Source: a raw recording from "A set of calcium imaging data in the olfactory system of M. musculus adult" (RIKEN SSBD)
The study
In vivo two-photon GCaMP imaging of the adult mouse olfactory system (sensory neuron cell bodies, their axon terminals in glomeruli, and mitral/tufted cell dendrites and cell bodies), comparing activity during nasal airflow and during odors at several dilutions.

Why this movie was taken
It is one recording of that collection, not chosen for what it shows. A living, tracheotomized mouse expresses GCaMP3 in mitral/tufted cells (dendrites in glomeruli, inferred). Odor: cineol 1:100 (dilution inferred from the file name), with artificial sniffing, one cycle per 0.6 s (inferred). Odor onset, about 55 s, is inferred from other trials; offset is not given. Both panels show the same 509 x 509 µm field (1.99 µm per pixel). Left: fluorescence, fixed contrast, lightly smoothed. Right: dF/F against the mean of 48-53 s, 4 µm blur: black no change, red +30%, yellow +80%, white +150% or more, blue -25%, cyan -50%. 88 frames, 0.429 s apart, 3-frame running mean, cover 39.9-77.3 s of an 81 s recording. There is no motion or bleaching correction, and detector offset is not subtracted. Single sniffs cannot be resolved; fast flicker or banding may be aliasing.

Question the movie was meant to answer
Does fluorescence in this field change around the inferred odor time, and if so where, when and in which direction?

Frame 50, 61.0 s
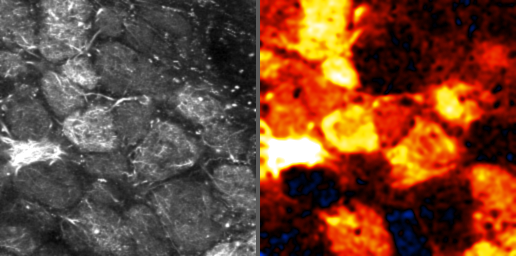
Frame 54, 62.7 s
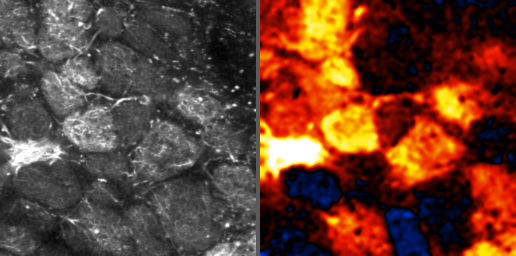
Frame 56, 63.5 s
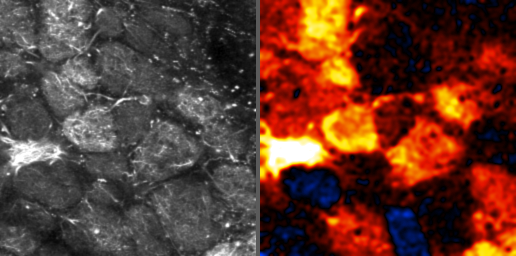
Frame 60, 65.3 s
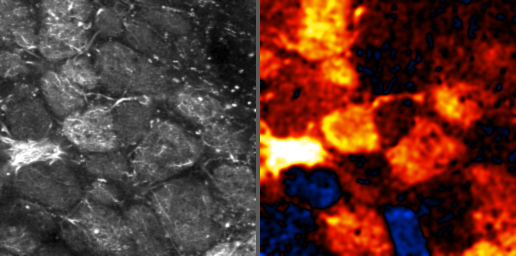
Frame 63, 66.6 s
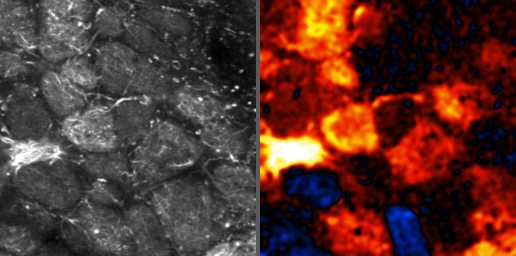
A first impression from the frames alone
Touching glomeruli reach similar peaks but hold cineol excitation for very different times. Frames: the triangular tufts reach about 150% at 57.1 s, then fall to about 30% by 61.0 s and 14% by 62.7 s, while the rounded tufts are still near 75% and then 72%. Both share indicator, depth, scan lines and airflow, so bleaching, GCaMP3 decay or a drop in delivered odor cannot alone explain the difference. The notes say it recurs in two further trials. Inference: receptor adaptation, GABA-B inhibition of sensory terminals or intraglomerular inhibition of tufts differs by glomerulus, so the set of active glomeruli changes during constant odor.

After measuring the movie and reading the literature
Neighbouring smell glomeruli adapt at different speeds
In a mouse smelling cineol, two touching glomeruli light up almost together, but one fades within about two seconds while its neighbour stays active until the odor apparently ends, in all three recordings of this one field.

What could not be tested comes first. Only mitral/tufted dendrites of one field were imaged, with one odor and dilution and no odor trace, so the cause and site of the difference are inferred.

What is seen is firm: in 3 of 3 movies, two touching glomeruli respond together and part company. On the display scale the triangular one reaches about +140% (clipped) and the round one about +120-126%. At 61.0 s they stand at 30% and 78%, and at 62.7 s at 14% and 73%. 'Similar peaks' is loose: the nearly unclipped gray panel puts the triangular peak about a quarter higher. The triangle halves in 1.7 s in every trial, the round one in 6.4-6.9 s.

The contrast is more than 20 times baseline noise, holds in every sampled sub-region, and changes sharply at the shared border. Motion is below half a pixel, and a process crossing the triangle's edge stays active. The running mean cannot create it: in simulation it shifts half-times by 0.04 s or less. The excerpt contains baseline, response and recovery, so excerpting cannot create it either.

The pair is not two classes. Late/peak ratios of 13 regions run from 0.08 to 0.79, with the triangle lowest in 3 of 3 movies. Nearly all regions still active fall together at about 67-68 s, apparently at odor-off (11 of 12, 12 of 12 and 11 of 11).

A fading odor seen by receptors of different affinity was the rival worth testing. Without memory, the triangle should have one level for each level of the round glomerulus. It is instead higher on the rise: at round = 50%, 31-40% against 6-8%. Correcting for indicator lag leaves this clear in two movies but weak in Cineol_9 (gray, 0.12-0.15 against 0.07-0.08). The triangle also starts slightly late, as low affinity would predict. So adaptation is favoured, not proven, and uneven odor delivery within the nose stays open.

Published work favours the input as main source: adaptation of glutamate drive tracks that of mitral/tufted calcium, blocking multisynaptic transmission changes it modestly, and nerve-evoked responses survive habituation. Against this, output can adapt more than input, so inhibition may contribute.

The nearest paper opened, PMC8474650, already reports that glomeruli differ in mitral/tufted adaptation. What remains new is one clean, repeatable example in a touching pair. The source paper could not be inspected and may plot these traces.

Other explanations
1. Circuit truncation (intraglomerular or lateral inhibition, GABA-B on terminals) as main cause, about 23%. For: output can adapt more than input; blocking postsynaptic excitation reduces some adaptation. Against: GABA-B block raised gain without altering inhalation-linked dynamics, though that does not test a seconds-long decay.
2. Falling odor concentration with different affinities, or different odor courses in different epithelial zones, about 14%. For: most glomeruli sag; the triangle reaches 25% of peak later (55.65 vs 55.37 s), as a low-affinity glomerulus would. Against: a memoryless response to one shared concentration predicts equal triangle levels at equal round levels. With lag correction of 0-0.9 s the normalized triangle level is 0.22-0.31 on the rise vs 0.05-0.11 on the fall in Cineol_7 and Cineol_8, but only 0.12-0.20 vs 0.07-0.08 (gray) or 0.14-0.26 vs 0.07 (colour) in Cineol_9. Sustain shows no significant relation to onset (rho -0.37, p 0.21) or peak (rho -0.28, p 0.35), but 13 regions is low power. Zone-specific delivery is not excluded.
3. Indicator decay, bleaching, focus, motion, scaling or averaging, under 3%.
4. Different mitral/tufted dendrite mix, about 5%; untestable here.

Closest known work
Nearest: PMC8474650 (Storace and Cohen 2021; passages opened). Same: mitral/tufted glomerular calcium imaging; states that M/T cells in different glomeruli 'exhibit quite different degrees of adaptation'. Differs: mostly awake mice, other odors and indicators, much of the analysis on repeated presentations. Left as new: only this cineol example in a touching pair with a sharp border.
PMC8059884 (Moran et al. 2021; passages opened): same - glomeruli in one field, same odor, differ in adapting, sustained or facilitating glutamate drive, with matching M/T calcium; depends on concentration. Differs - glutamate sensor, shorter odors.
PMC8578712 (passages opened): blocker tests of that drive.
PMC4585128 (passages opened): habituation after a 30 s odor attributed to reduced peripheral input.
PMC11908152 (passages opened): concentration-dependent M/T heterogeneity, explicitly not adaptation.
PMC6666444 (Lecoq 2009): cited in checks, not available.

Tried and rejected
Drift and repeated frames: not the cause. Peak clipping: the contrast persists in the nearly unclipped gray panel. 3-frame averaging: simulated half-time change 0.04 s or less. Region choice: no overlap of sub-regions. Shared memoryless concentration decline: disfavoured, clearly in 2 of 3 movies, weakly in Cineol_9. Onset order or peak size predicting duration: no significant relation in 13 regions. Carry-over between trials: triangular peaks do not shrink over trials 7-9 (2.06, 2.07, 2.09). Not run: offset subtraction on raw unaveraged frames, which were not available; a constant offset would scale each dF/F trace without changing its decay shape.

